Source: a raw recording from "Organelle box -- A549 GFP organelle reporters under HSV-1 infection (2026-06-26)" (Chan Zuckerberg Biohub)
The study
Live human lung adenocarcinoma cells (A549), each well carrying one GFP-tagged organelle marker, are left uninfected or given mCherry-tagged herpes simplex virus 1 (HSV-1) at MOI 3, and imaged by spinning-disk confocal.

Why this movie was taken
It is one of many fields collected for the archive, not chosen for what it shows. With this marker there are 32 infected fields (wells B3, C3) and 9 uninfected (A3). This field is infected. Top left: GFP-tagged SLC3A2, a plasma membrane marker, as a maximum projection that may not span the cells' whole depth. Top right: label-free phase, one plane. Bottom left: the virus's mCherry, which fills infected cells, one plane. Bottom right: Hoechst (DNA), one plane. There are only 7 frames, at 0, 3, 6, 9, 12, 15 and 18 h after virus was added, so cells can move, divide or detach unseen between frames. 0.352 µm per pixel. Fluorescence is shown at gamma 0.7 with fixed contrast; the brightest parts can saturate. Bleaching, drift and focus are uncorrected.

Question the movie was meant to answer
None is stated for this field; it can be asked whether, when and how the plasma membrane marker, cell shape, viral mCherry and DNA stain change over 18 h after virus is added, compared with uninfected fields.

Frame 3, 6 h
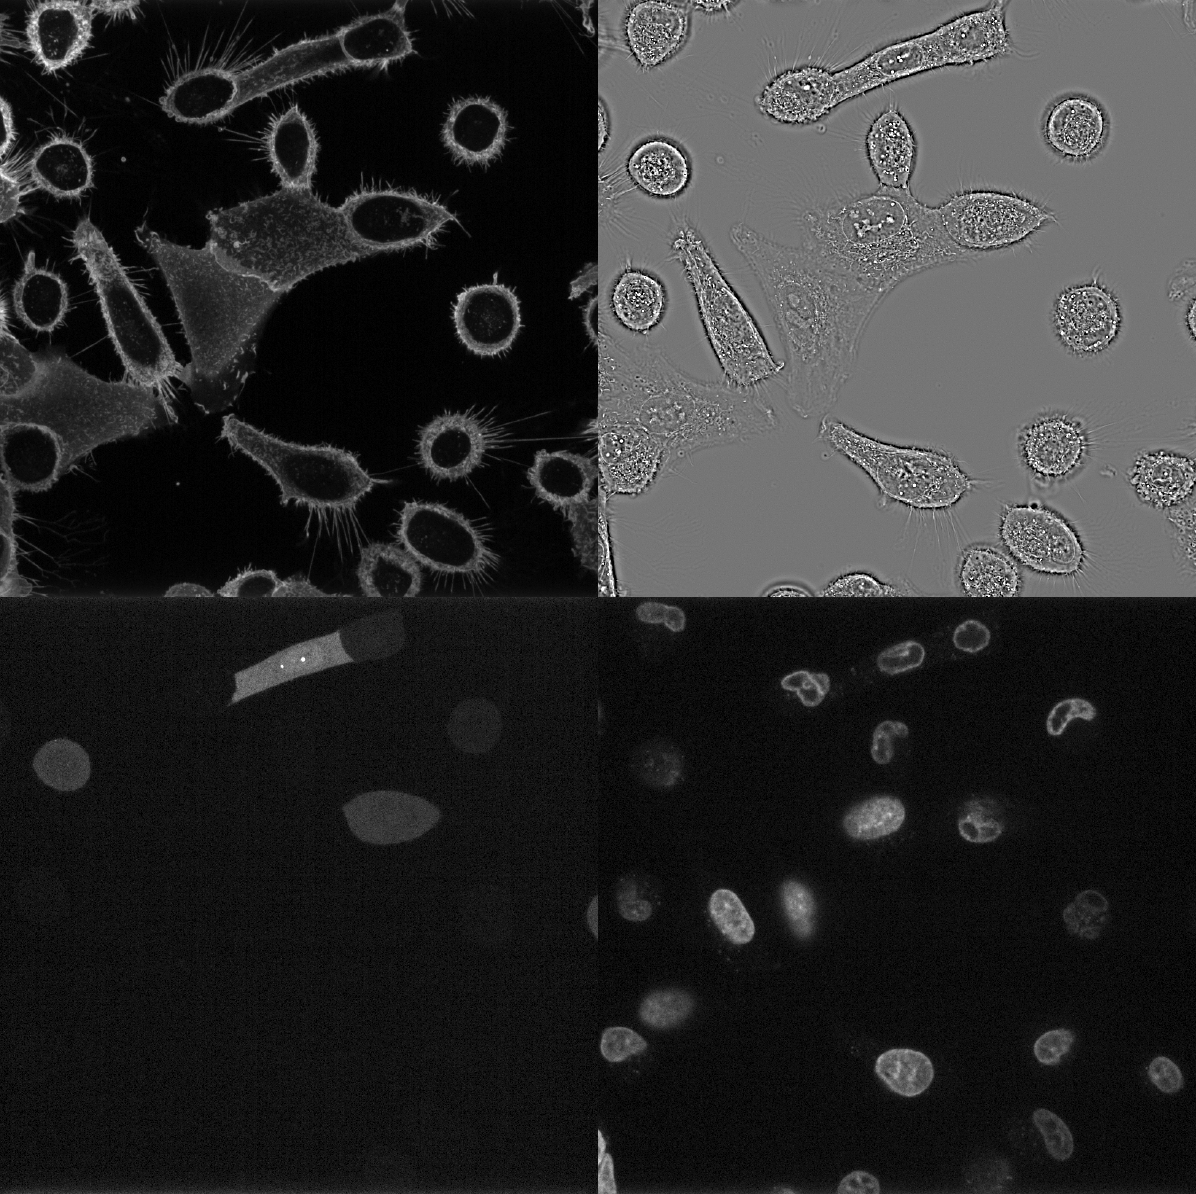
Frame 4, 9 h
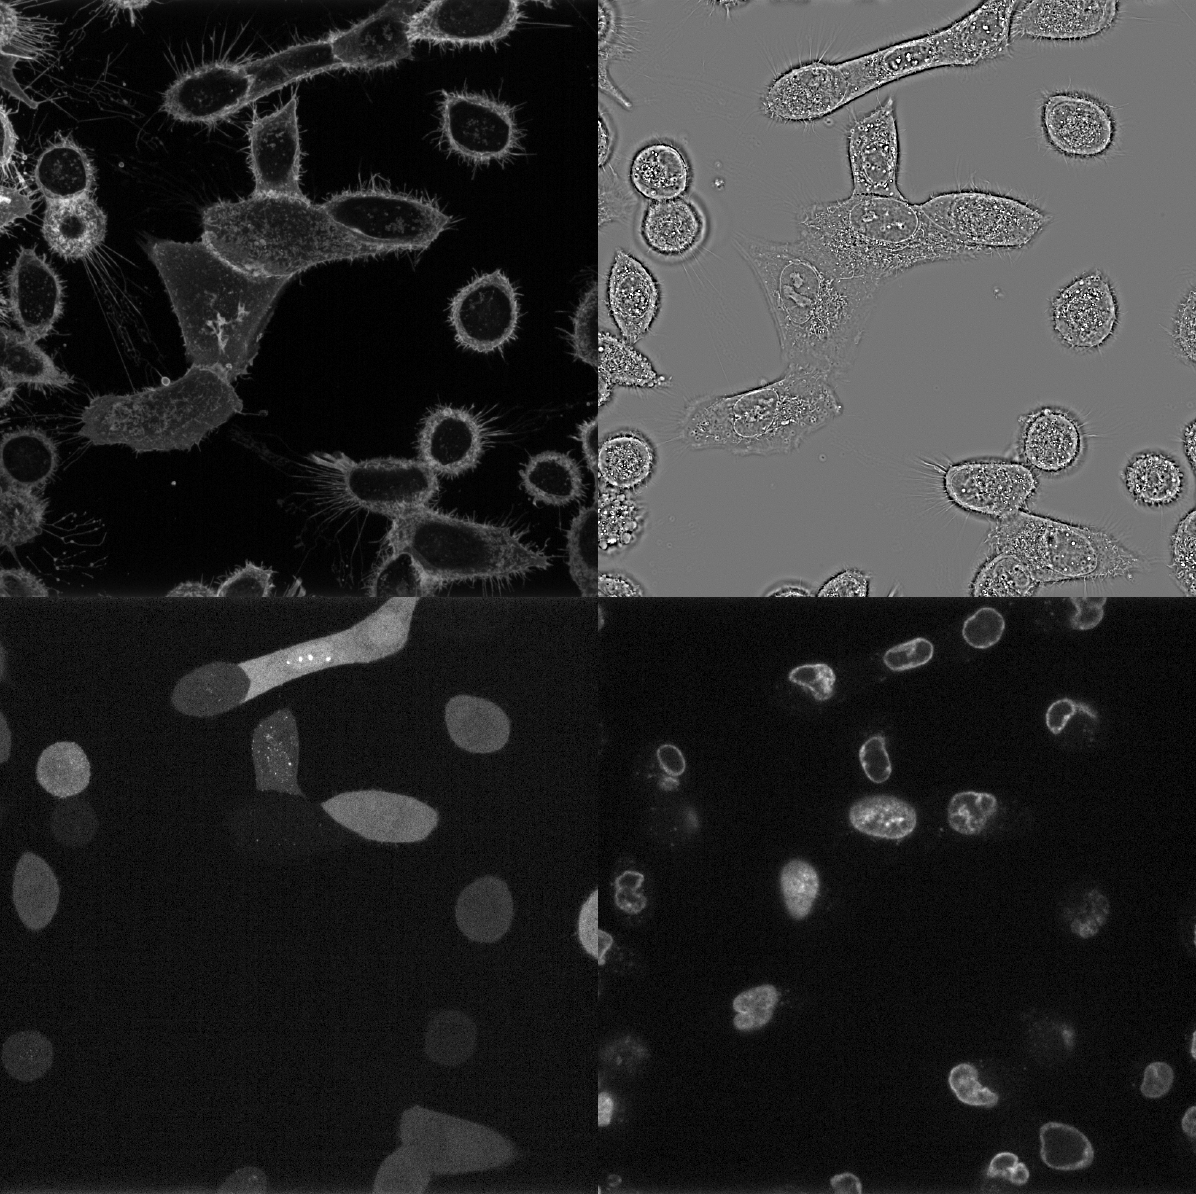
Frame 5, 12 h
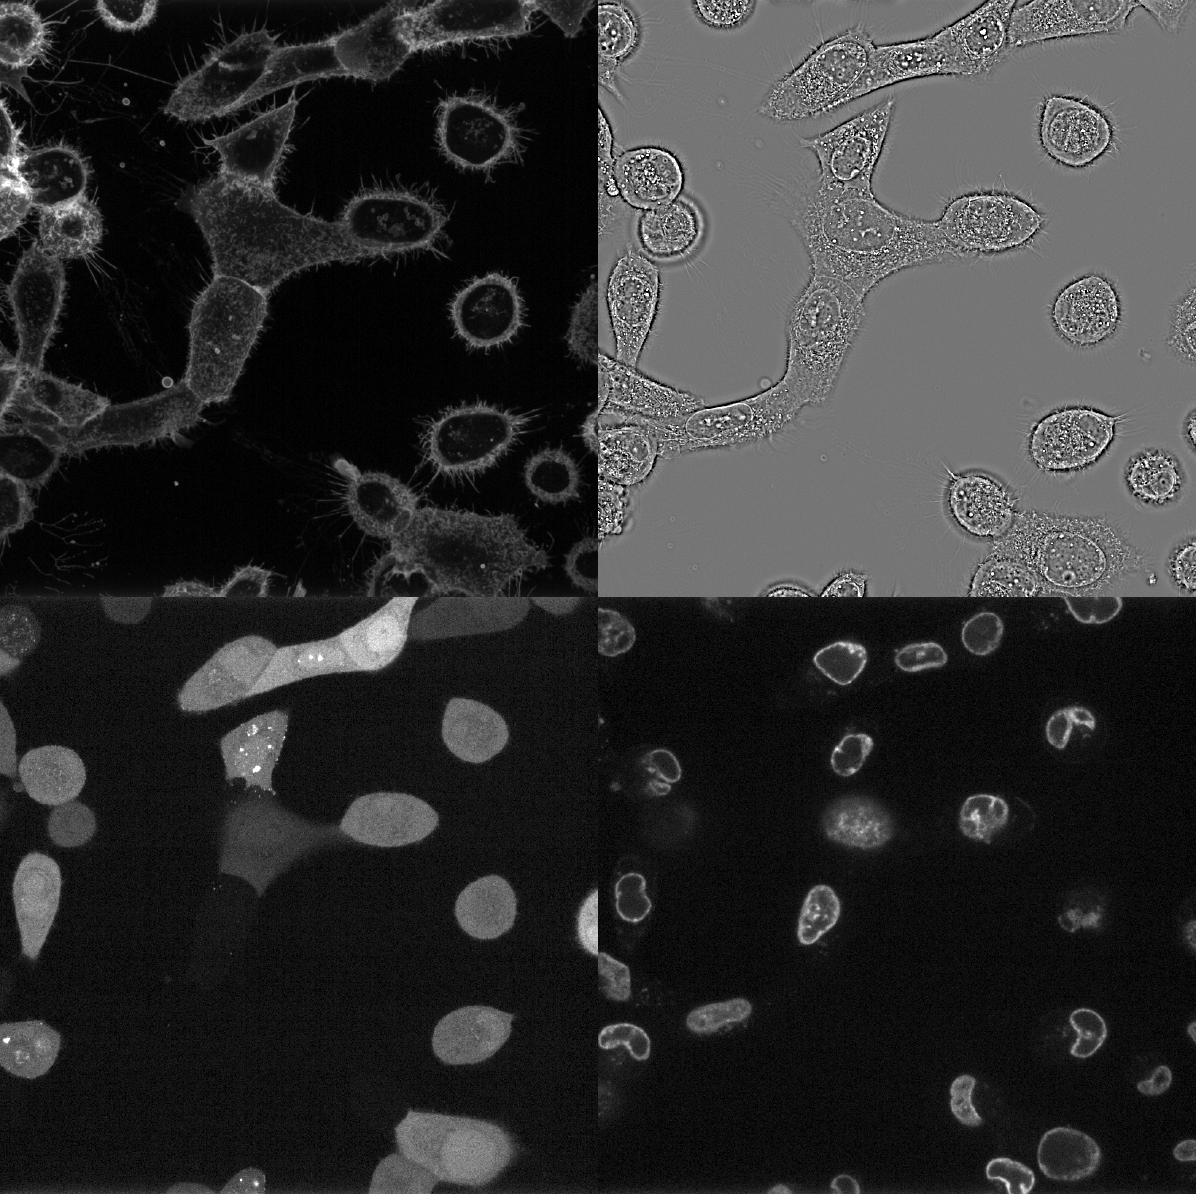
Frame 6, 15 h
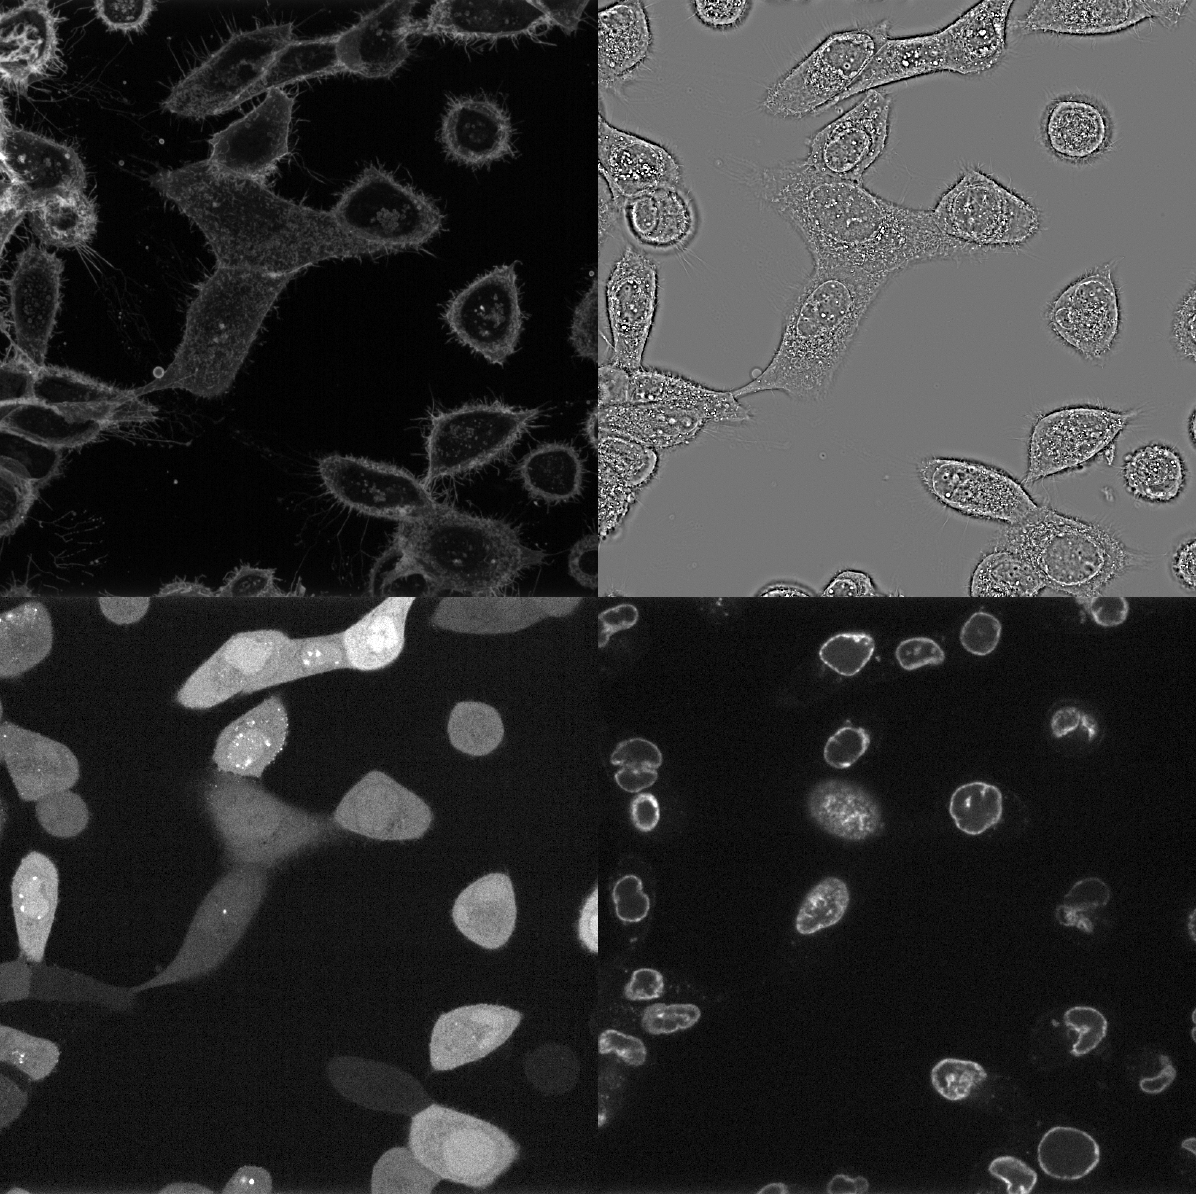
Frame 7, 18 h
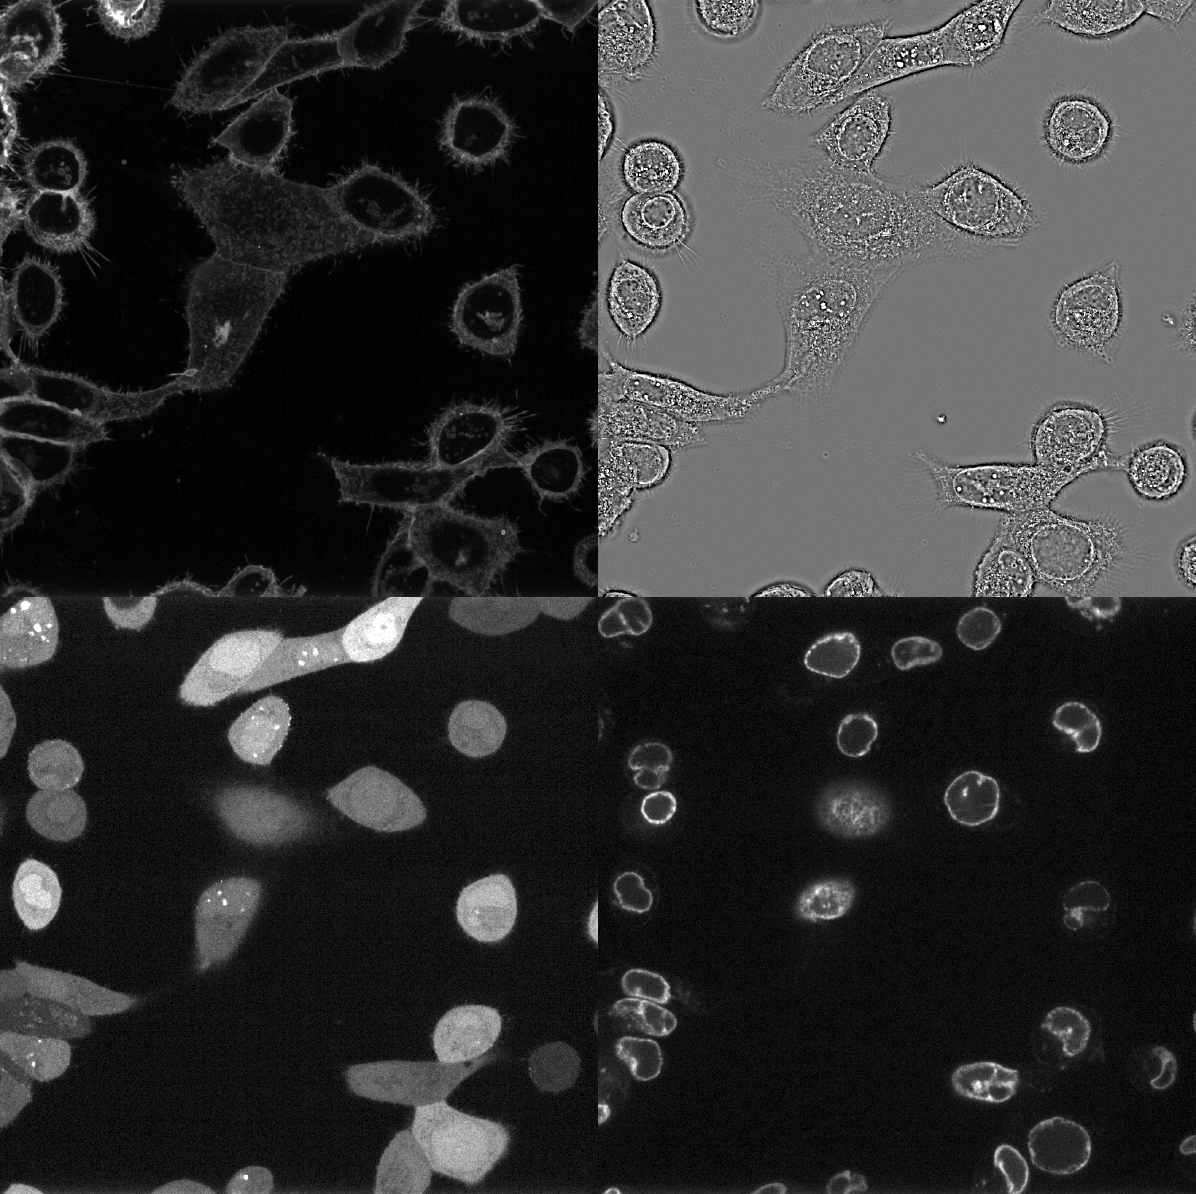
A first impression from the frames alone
Nuclear accumulation of mCherry does not follow order of infection: the first positive cell keeps discrete puncta while both later neighbours fill their nuclei. Seen: the first positive cell has two puncta over its nucleus at 6 h and about four from 9 h, without obvious whole-nucleus enrichment by 18 h. Both neighbours turned positive later, yet show a bright nucleus from 12 h that strengthens by 18 h. Inference: the two patterns may be alternative states, such as different viral dose, nuclear-envelope permeability, reporter retention or aggregation, rather than successive stages. A single optical plane could hide some nuclear signal in the first cell.

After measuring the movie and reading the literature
First infected cell does enrich nuclear reporter
The first cell to light up with the virus's red reporter has a nucleus slightly brighter than its cytoplasm, as most infected cells here do; this was probably overlooked because its dots dominate and its neighbours become much brighter.

The tests that would settle mechanism (photobleaching recovery, mCherry z-stacks, ICP8 and lamin staining) cannot be run on these movies. What can be tested is whether the first cell lacks nuclear enrichment, and it does not.

The description is partly right. The first positive cell is faint at 3 h, has two clear puncta over its nucleus at 6 h and about four from 9 h; both neighbours turn positive later and have plainly bright nuclei from 12 h. But with puncta excluded, gamma undone and background subtracted, the first cell's nucleus exceeds its cytoplasm in 5 of 5 frames: 1.16, 1.11, 1.16, 1.17, 1.20, with a step at the Hoechst edge. The left neighbour reads 1.27, 1.20, 1.22 at 12-18 h. Against this reading, the first cell is lower at 12 h and always lower than the right neighbour (1.22-1.32, the last two frames partly saturated). The difference is of degree.

Four infected fields give 50 usable tracks: 46 have N:C above 1 and 36 above 1.1. Four do not exceed 1, so enrichment is usual, not universal. Puncta do not separate groups: median 1.19 with (n=22), 1.17 without (n=28), p=0.91. The distribution fits one group better than two, and the same test detects a synthetic two-state case. The ratio tends to rise within cells (10 of 12 tracks), though the pooled link to time since onset is weak (p=0.12). Fields from one well are not independent; the tracks are automatic with 3 h gaps.

Artefacts: mCherry and Hoechst are single planes, so projection cannot create the pattern, but out-of-plane cytoplasm can dilute the ratio. Hoechst bleed-through is excluded in the uninfected field opened (nuclear excess -0.24 ± 1.03 units, 165 nucleus-frames). Fixed contrast, gamma and saturation plausibly hid the first cell's enrichment; that is inference. No averaging was applied.

What remains is level. The first cell is flat from 9 h (513 to 535) while neighbours reach 726 and at least 944. Plateaus also occur in later-starting cells in three other fields, so this is not a distinct early-cell state.

Puncta association with phase granules is suggestive: clear at 18 h in 3 of 4 infected fields, none at 9 h. Their identity is untested.

There is no source paper. The nearest opened work, PMC5671993, already shows asynchronous single-cell HSV-1 onset with an mCherry reporter. The two-state finding is not supported and scores low.

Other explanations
1) Two alternative states (dose, envelope permeability, retention, aggregation). For: the first cell plateaus and its nucleus enlarges little. Against: enrichment in the same plane, no puncta link (22 vs 28 tracks, p=0.91), no bimodality. The decisive tests, photobleaching, z-stacks, ICP8 and lamin staining, cannot be run here. About 0.05.
2) Enrichment is a stage that rises with time. Within-track slope is positive in 10 of 12 tracks with at least 3 usable frames, median +0.007 per h; pooled Spearman against time since onset 0.22, p=0.12; against movie time 0.45, p=0.0009; nuclear area 0.34, p=0.01, all with repeated measures. A weak rise is likely (about 0.6) and fits the main explanation.
3) Puncta are vesicles or lysosomes over the nucleus. For: in the first cell they lie on or beside refractile phase granules; at 18 h puncta are on stronger phase contrast than nearby positions in 3 of 4 infected fields (p=0.0015, 0.0135, <0.0005; fourth p=0.08). Against: 0 of 4 fields at 9 h, 2 of 4 at 12 h and 1 of 4 at 15 h reach p<0.05; fields and times were tested without correction. About 0.4; nuclear bodies not excluded.
4) Focus. One plane, or out-of-plane cytoplasm above or below the nucleus, biases the ratio by an unknown amount, mostly towards 1; not testable here.

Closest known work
Nearest, PMC5671993 (opened, passages read): mCherry-NLS HSV-1, MOI 5, time-lapse of single Vero cells; onset differs by more than 3 h, with per-cell red-fluorescence curves. Same: asynchronous onset at similar MOI. Differs: NLS reporter, other cell line, no N:C ratio or puncta in the passages read. What is left as new: only a descriptive N:C of about 1.2 for this reporter in A549, not a finding.
PMC10901367 (opened, passages): single-cell HSV-1 reporters; early-reporter onset poorly predicts late-reporter onset. No localisation in the passages read.
PMC2843706 (opened, passages): untargeted EGFP equal in nucleus and cytoplasm, EGFP-LC3 about 1.8-fold nuclear; uninfected COS-7 and HeLa. A reference for N:C.
PMC3931630 (opened, passages): mCherry persists in lysosomes; a route to puncta, no infection.
PMC12818678 (opened, passages): HSV-1 replication compartments enlarge and have low biomolecular density; does not give this ratio in the passages read.
PMC5473834, PMC5378911 (not opened, abstracts only): chromatin marginalisation.

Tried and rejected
Whole-ring medians were rejected for the three-cell cluster because ring sectors include background or a brighter neighbour. Border discs were discarded. The first disc script failed for the right and left cells and was redone. Population rings keep only pixels at 0.4-1.6 of the nuclear value, which pulls ratios towards 1 and could hide extremes. Nuclei over 5% saturated are excluded from the population, which removes the brightest cells. An 18 h-only correlation has n=6, including a negative one with puncta count (rho -0.83, p=0.04); it conflicts in sign with the whole set (rho +0.18, p=0.20) and is too small to use. Frame-level puncta medians (1.22 vs 1.15) overstate a difference that vanishes per track (1.19 vs 1.17).

